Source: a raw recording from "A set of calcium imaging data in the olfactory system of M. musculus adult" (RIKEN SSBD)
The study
Two-photon GCaMP imaging in living adult mice of sensory neuron cell bodies, their axon terminals in glomeruli, and mitral/tufted cell dendrites and cell bodies. The collection was made to compare activity during nasal airflow (natural breathing, artificial sniffing or continuous flow) and during odors at several dilutions.

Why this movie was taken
It is one odor trial in a tracheotomized mouse, with GCaMP3 in mitral/tufted cells (dendrites in glomeruli, inferred). Odor: benzaldehyde 1:100 (inferred from the label), lasting 12 s. Onset is not recorded; about 55 s is inferred from signal timing in sampled trials of the series. Artificial sniffing, one cycle per 0.6 s (inferred). Both panels show the same 465 x 24 µm strip. Top: fluorescence, gray. Bottom: dF/F against the 48-53 s mean, blurred by 4 µm: black no change, red +30%, yellow +80%, white +150% or more, blue -25%, cyan -50%. Frames are 0.108 s apart, each the mean of 3 scans, covering 48.0 to 75.9 s of an 81 s recording. No motion or bleaching correction, so drift can mimic signal.

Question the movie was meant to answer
Does fluorescence along the strip change around the odor period, and if so where, when and in which direction?

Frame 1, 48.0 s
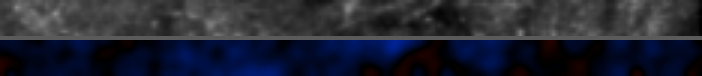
Mitral and tufted cells, the output neurons of the olfactory bulb, send apical dendrites into glomeruli, where axons of sensory neurons sharing one odorant receptor release glutamate onto them. Depolarization and spikes let calcium into these dendritic tufts, and GCaMP3 brightens as it binds that calcium. Periglomerular and short-axon cells add inhibition, so in other bulb recordings an odor excites some glomeruli and suppresses others. Because the trachea is cut, a pump draws air through the nose, probably every 0.6 s; sensory neurons also respond to airflow pressure, so even clean air can drive the network rhythmically. The experiment adds benzaldehyde to that drive and asks which dendrites raise or lower their calcium.

For now the bulb is probably in its pre-odor state. GCaMP3 gives a dim, mottled neuropil signal with a few brighter spots and oblique processes, likely dendrites, though the narrow strip does not outline whole glomeruli. Calcium signal sits slightly below the 48–53 s mean along much of the strip, with small patches just above it, and no stretch is strongly active. This shallow, widespread dip could be a low phase between sniffs, slow network fluctuation, or drift and noise; a single frame cannot separate them.

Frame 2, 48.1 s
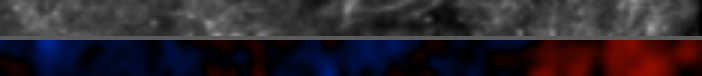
Mitral and tufted cell dendrites at one end of the strip have abruptly raised their calcium, well before the inferred odor onset, so benzaldehyde is probably not the cause. Within about 0.1 s, a stretch of roughly 110 µm goes from slightly below baseline to about 10% above it, locally close to 20%, while most of the remaining neuropil stays near or just under baseline. That span would fit one or two mouse glomeruli, whose median diameter is about 78 µm [PMC12686850], and a slightly weaker gap within it hints at two tufts or clusters, though no borders are visible.

A likely driver is the artificial sniff: airflow excites some sensory neurons, their shared glutamate input depolarizes sister dendrites together, and calcium enters the tuft within a frame or two. A spontaneous network burst is also possible. The bright processes there intensify without obvious sideways displacement, which argues against lateral drift but not a brief focus shift. Recurrence near every 0.6 s would support sniff locking.

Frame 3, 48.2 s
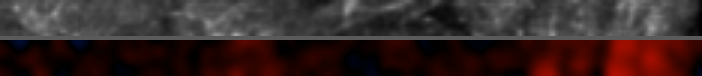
Mitral and tufted cell calcium is now rising weakly along most of the strip, about 0.1 s after the first dendrites responded. Neuropil that sat slightly below baseline is now a few percent above it, and a second stretch, about a third of the way along from the quiet end, reaches about 5%, locally 10%. The early-responding dendrites climb a little further, to about 15% and locally 20% in their outermost 50–60 µm, and the weaker gap beside them persists, which favors two separately driven clusters.

One sniff could produce this order if glomeruli differ in airflow sensitivity: strongly driven tufts cross GCaMP3's detection threshold first, and weaker ones follow. Shared network excitation could also spread the signal. The weak component is close to frame-to-frame flicker, and out-of-focus neuropil or a small focus shift could raise the whole strip together. The stronger cluster is harder to explain that way, because its gain is local and has lasted two frames.

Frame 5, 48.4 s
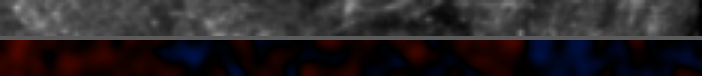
The mitral and tufted dendrites that brightened first have lost their whole signal within about 0.2 s. The outermost tufts drop from about 15% above baseline to 7% in one frame, then to baseline, and the neighbouring cluster ends about 3% below it. Weak gains of a few percent remain at the opposite end and in places along the strip, close to frame-to-frame flicker.

This is what a brief burst of calcium entry followed by rapid clearance would look like. At body temperature GCaMP3 lets go of calcium with a half-time of about 0.13 s [PMC4630588], so it can lose a little under half of a signal in each frame here, and a thin dendrite extrudes and buffers calcium quickly. The fall therefore fits the end of one sniff's volley, perhaps helped by inhibition that stops further entry, and does not need tissue movement. A small depth shift from breathing, heartbeat or the pump cannot be excluded, since the processes simply dim in place. A 0.6 s recurrence alone would not settle it, because the pump could also move tissue.

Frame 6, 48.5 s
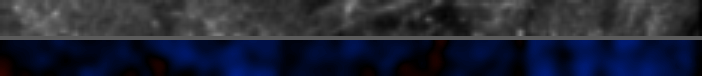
Mitral and tufted cell dendrites now look dimmer almost everywhere along the strip: in one frame, neuropil that was near or a little above baseline falls to roughly 3–8% below it. The drop is deepest in the dendrites that pulsed first and in the second stretch that had weakly risen, with only small patches still slightly above the mean.

Dendrites driven at every sniff would pass through such a trough between sniffs, and since the baseline averages peaks and troughs together, falling below it need not mean inhibition. The widespread dip also resembles the one about 0.5 s earlier, which hints at a rhythm but is too little to establish a 0.6 s cycle.

The fall comes later in most of the strip than in the first dendrites, as expected if each tuft empties after its own peak. Its speed is within reach of GCaMP3 at body temperature, so calcium clearing between sniffs is enough to explain it. A small depth movement could still add to it; lateral shift is not evident.

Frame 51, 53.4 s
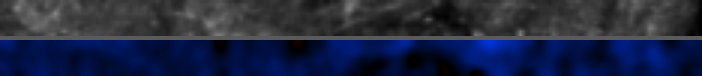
The bulb still appears to be in its pre-odor state, with mitral and tufted cell output rising and falling once every 0.60 s, the expected artificial sniff. Each cycle carries most dendrites from about 6% below baseline to 6% above it, and the leading dendrites a little further, to about 10%. All neuropil is now roughly 4–12% below the mean, a deeper trough than at 48.5 s but within the cyclic swing.

The same order in every cycle rules out a one-off burst. The two leading clusters rise and fall together, about 0.1 s before most other dendrites, and the lag jumps over about 30 µm at the border with the next territory and does not grow steadily along the strip. A steady focal tilt would give a gradient; glomeruli with different airflow latencies would give steps, so neural drive is the better reading. Sideways movement in time with the pump is no more than about 0.1 µm.

One tuft also departed from the rhythm. Between about 49 and 50 s a single stretch of roughly 45 µm next to the leading clusters sat up to 13% below its usual level, while its neighbours kept cycling, then recovered to slightly above it. This is probably a spontaneous lull in one glomerulus, before any odor. An odor response must outlast or reshape these fluctuations.

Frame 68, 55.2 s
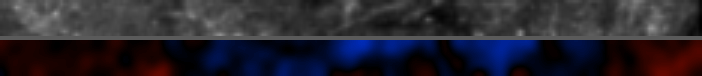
Mitral and tufted dendrites at the quiet end may be starting to break from the sniff rhythm, a possible first sign of benzaldehyde. In the latest cycle, calcium signal rises first in the usual leading dendrites and reaches the quiet end about 0.1 s later, then falls in the same order. As the leaders rise again, roughly 110 µm of neuropil at the quiet end is also about 3% above baseline, locally more. One cycle earlier, at this phase, it was about 6% below. It had also stayed near baseline while the middle sank, and the middle remains about 5% down.

The change is small, but it is about four times the usual cycle-to-cycle scatter of these dendrites, and the leaders are slightly ahead of their usual rise as well. Odor-driven receptor input to one or two glomeruli could add calcium early in the sniff, before airflow alone would. The diffuse gain around processes that stay in place fits this, but a changed focal tilt could also do it. The onset time is itself inferred, so the match near 55 s is weak support; persistence through coming cycles is the test.

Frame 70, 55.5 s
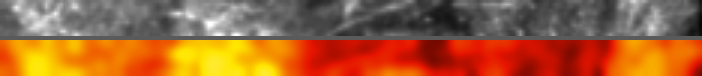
Benzaldehyde has probably reached the nose, and strong receptor input is now driving mitral and tufted dendrites. Within about 0.2 s, calcium signal climbs along the whole strip, well past the 10–15% peaks of earlier cycles. The sniff-leading dendrites reach about 40% first and a patch at the formerly quiet end about 30%, locally 45–60%. One frame later the quiet end and the stretch beside it overtake them, averaging 65–70% and locally over 80–90%, while the leaders gain less, to about 50%.

This new ranking suggests that odor, rather than airflow alone, now sets which glomeruli are driven hardest. Fairly abrupt edges on the strongest stretches fit separate tufts, and the quiet end's early gain now looks more like odor onset. The middle rises from about 5% below baseline to roughly 30% above it, through weaker input, shared excitation or out-of-focus light from neighbouring tufts.

Processes brighten in place, so pump-linked movement is unlikely to explain most of the gain, though it may add to it. Persistence remains untested.

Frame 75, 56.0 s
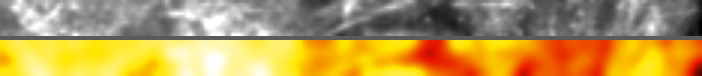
The odor response passes the persistence test: mitral and tufted tufts hold raised calcium across a full sniff cycle, then climb again. Dendrites beside the quiet end rise to roughly 100% above baseline, barely sag between peaks, and average about 120% on the next one, locally 150%. Benzaldehyde-driven receptor input probably keeps arriving with each sniff, and GCaMP3's calcium release is slow enough that successive responses add up.

The sniff-leading dendrites behave differently. They fall from about 55% to 25% within 0.3 s, and their neighbouring cluster sinks to about 10%, before both rebound, to about 70% and 45%. That rebound of some 45 points is about twice their pre-odor swing, so the odor seems to raise both their floor and the volley that each sniff delivers.

Meanwhile the middle keeps gaining, from about 30% to 70%, even while the leaders fall. Uniform tissue movement cannot produce these opposite trends, and the leaders' fall is no faster than calcium leaving GCaMP3 at body temperature would allow. No stretch shows odor-evoked suppression so far.

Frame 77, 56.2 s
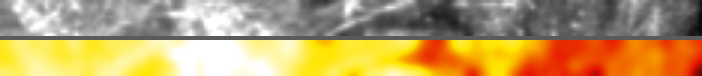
Benzaldehyde input is still building in the mitral and tufted tufts near the quiet end, while the sniff-leading dendrites have already passed this sniff's peak. Over the first 0.1 s, the tufts beside the quiet end reach or exceed 150% above baseline, where the display saturates, and the quiet end itself climbs from about 95% to 110%. Both then level off. The middle keeps gaining, from about 70% to 90%. The leaders hold near 70% before dropping to roughly 50% in the last frame, and the cluster beside them rises slightly, to about 50%, before slipping to 40%.

Strong receptor drive, perhaps prolonged by the tufts' own recurrent excitation, probably outpaces GCaMP3's calcium release at the responsive glomeruli; the leaders still follow the airflow rhythm. Their fall takes about a quarter of the signal in one frame, slower than the indicator could release calcium at body temperature, so weaker calcium entry between sniffs is enough to explain it.

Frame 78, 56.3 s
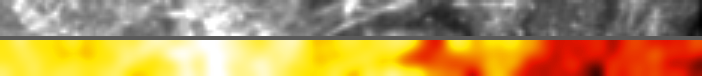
The sniff-leading mitral and tufted dendrites are dropping into their trough, and the strongly driven tufts near the quiet end now begin to sag too. Within 0.1 s the leaders and their neighbouring cluster fall from about 40–50% to 30–35% above baseline, with one small pocket nearer 10%. Beside the quiet end, the core at or above 150% narrows as its flanks slip to roughly 115–135%. The quiet end eases from about 105% to 90%, and the middle from about 90% to 85%.

Airflow and odor drive probably wane together between sniffs, so calcium entry falls everywhere, first where the sniff response comes earliest. The strong tufts still hold most of their signal, as expected if input continues and GCaMP3 releases calcium over a few tenths of a second. The leaders lose a share of their signal that the indicator can follow, so movement is not needed to explain it. They also remain well above their pre-odor troughs of about 10% below baseline, supporting an odor-raised floor rather than suppression.

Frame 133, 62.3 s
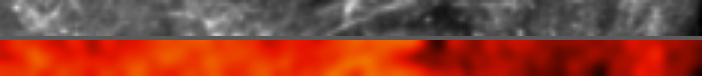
Benzaldehyde-evoked activity has faded strongly, though the inferred 12 s odor period should still be running. The strongest mitral and tufted tufts, beside the quiet end, fall from about 150% above baseline to cycle peaks near 50%. The middle declines less, from about 80–90% to roughly 30–50% across the cycle, so the early ranking has nearly flattened.

Adaptation of receptor neurons, with periglomerular inhibition of their terminals and of the dendrites, probably cuts the drive most where it was strongest. In other bulb recordings, habituation to prolonged odor mainly reflected reduced receptor input [PMC4585128], and blocking circuit transmission lessened adaptation of that input at many glomeruli [PMC8578712]. A weakening odor supply or earlier odor end is also possible. Slow focus drift is less likely, because the strongest tufts fall further than the middle in repeat trials too.

The sniff rhythm persists: leading dendrites rise first, to about 50% and locally 65%, and the quiet end peaks about one frame later. The strong tufts swing between roughly 25% and 45–50%, about 20–25 points per sniff. They swung by about as much near 56 s, on top of a far higher level, so it is mainly the sustained part of the response that has gone. Even troughs remain above baseline, so the response has shrunk without becoming suppression.

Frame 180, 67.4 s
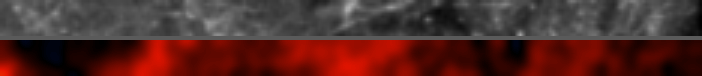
Mitral and tufted output continues to fade toward its pre-odor level, but unevenly: the middle tuft now holds the strongest calcium signal. Around the oblique processes, a stretch of about 65 µm still peaks near 45% above baseline, locally 55–60%, and keeps roughly 20% in the trough. The sniff-leading dendrites now peak near 35%, and the formerly strongest tufts beside the quiet end near 30%. In the trough the leaders and much of the quiet end sink to within about 5–7% of baseline, with small patches just below it, while the formerly strongest tufts keep about 14%.

One possibility is that receptor adaptation and inhibition have cut the initially strongest glomeruli most, while weaker or slower input sustains the middle one. Its sharp edge toward the leaders supports a separate tuft.

Through the last full cycle, near 66.9 s, the leaders still rise and fall first. In the final frame, however, their next rise is due and has barely begun: they sit near 7%, where the last cycles had reached about 25–30%. This is a possible first sign that odor drive has stopped, close to the inferred end near 67 s, though one frame cannot prove it. Troughs are no deeper than before odor, giving no evidence of suppression.

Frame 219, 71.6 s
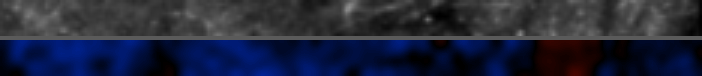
The mitral and tufted network has left its odor response and settled below its pre-odor level. The sniff due at about 67.4 s brings only a stunted rise. Within about 0.5 s the leading dendrites and much of the quiet end pass below baseline, while the middle and the formerly strongest tufts decay to it over about a second and small pockets at tuft borders linger longer. Much of the strip then stays low, with the sniff rhythm reduced. Over the latest full cycle most neuropil is about 5–15% under baseline, with local troughs near 20%, and the middle tuft that held out longest has lost its lead. Before odor, the same dendrites climbed above baseline at each peak. Now mainly the 40–60 µm cluster beside the outermost leaders does so, reaching about 5–10% and falling back to just below baseline.

This fits loss of benzaldehyde drive followed by an undershoot: adapted receptor neurons, lingering periglomerular inhibition or dendritic afterhyperpolarization could blunt each airflow response. It is the first candidate for suppression below the pre-odor level. Uncorrected bleaching would also lower fluorescence, but it should not spare one cluster; a similar dip follows odor in repeat trials with little or no downward baseline trend. Slow focus drift remains possible. Bleaching should persist, whereas a physiological undershoot should recover.

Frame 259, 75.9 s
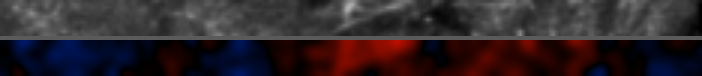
The mitral and tufted network has partly recovered from its post-odor undershoot, but only in places. Since about 72.5 s the stretch between the middle and the outermost leaders has again risen above baseline in many sniffs, by up to 10–15%. The middle tuft follows more slowly: in the latest cycle it climbs to about 10%, locally 20%, one frame after the neighbouring clusters peak near 5–10%. Its lost lead at 71.6 s was therefore temporary. The outermost leaders still start each cycle from about 15% below baseline and barely reach it, where before odor they peaked near 10%. The quiet end stays about 5–12% below, and the strongest odor responders beside it come within about 3% of baseline at their peak.

Bleaching alone cannot reverse, so returning airflow-driven input, perhaps as adaptation or inhibition wanes, is likely in the middle and the clusters beside it. The leaders and the quiet end may remain adapted or inhibited longer, but bleaching or a slow focus change could also hold them down. How far they lag does not simply follow how strongly they had responded to the odor.

Overall, benzaldehyde probably raised calcium everywhere, most near the quiet end; suppression during odor was not seen, and an undershoot afterwards is likely, though its cause is unproven.

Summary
Mitral and tufted dendrites take receptor input in glomeruli, and GCaMP3 reports their calcium. From 48 to 55 s, the network rose and fell by roughly 10–20% every 0.60 s. Two clusters at one end led most other dendrites by about 0.1 s, with a step in timing at a territory border, probably because artificial sniffs drive glomeruli at different latencies. One tuft of about 45 µm paused on its own near 49–50 s. At about 55.2–55.5 s, benzaldehyde probably arrived: calcium rose along the whole strip, and tufts near the quiet end overtook the leaders, reaching 150% or more by 56.2 s. The response peaked near 56–57 s, declined steeply until about 61 s, then more slowly, with every sniff still visible. Receptor adaptation and inhibition could produce that decline. The last full odor cycle peaks at 66.9 s, the next fails near 67.4 s, and the signal decays over 0.5–1 s. The response lasts about 12 s, making an early odor end unlikely. A shallow dip follows, with recovery by 75.9 s in the middle and the clusters beside it, but not in the outermost leaders or quiet end.

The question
The movie answers this clearly for increases and partly for decreases. Dendritic fluorescence rises along the entire strip from about 55.2–55.5 s, most in tufts near the quiet end, moderately in the middle, and with the deepest dips between sniffs in the leaders. Frames at 55.5, 56.0 and 56.2 s show the rise, 62.3 s the partial decline, and 67.4 s the end. No stretch falls below its pre-odor average for a full cycle while the response lasts. Afterwards, averaged over whole sniff cycles, most of the strip sits about 5–10% below its pre-odor level at 69–72 s. Three repeat trials show a similar overall dip despite different baseline trends, so bleaching alone is unlikely; focus change is not excluded. Onset was not recorded, and without clean-air trials the odor is inferred as the cause, although the rise and its 12 s duration recur in each repeat.

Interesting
1. The strongest tufts kept only about a quarter of their early response at 62–67 s, the middle tuft nearly half. The same contrast appears in all three repeat trials, so focus drift is an unlikely cause and glomeruli probably differ in adaptation or inhibition. Confidence is fairly good for the difference, low for the mechanism. Imaging receptor terminals and mitral/tufted tufts together, across dilutions, would separate input from circuit effects.

2. The sustained and the sniff-locked parts of the response adapt differently. In the strongest tufts the average level fell more than fourfold, while the swing per sniff fell only from about 35 to 22 points. Each sniff may still deliver a fresh volley after steady drive has adapted. Confidence is moderate, because the display clips the highest values. A faster indicator and lower odor doses would test it.

3. Sniff timing depends on the glomerulus and changes with odor. The leaders peaked about 0.05 s later in the sniff during odor than before, and returned most of the way afterwards; a similar delay appears in repeat trials. Stepwise timing, reversible shifts, and falls no faster than GCaMP3 unbinding at body temperature (half-time about 0.13 s [PMC4630588]) all favor neural activity over tissue movement. Confidence is fairly good in the timing, moderate in its neural origin. Varying or stopping the pump, with a calcium-insensitive reference dye, would test it.

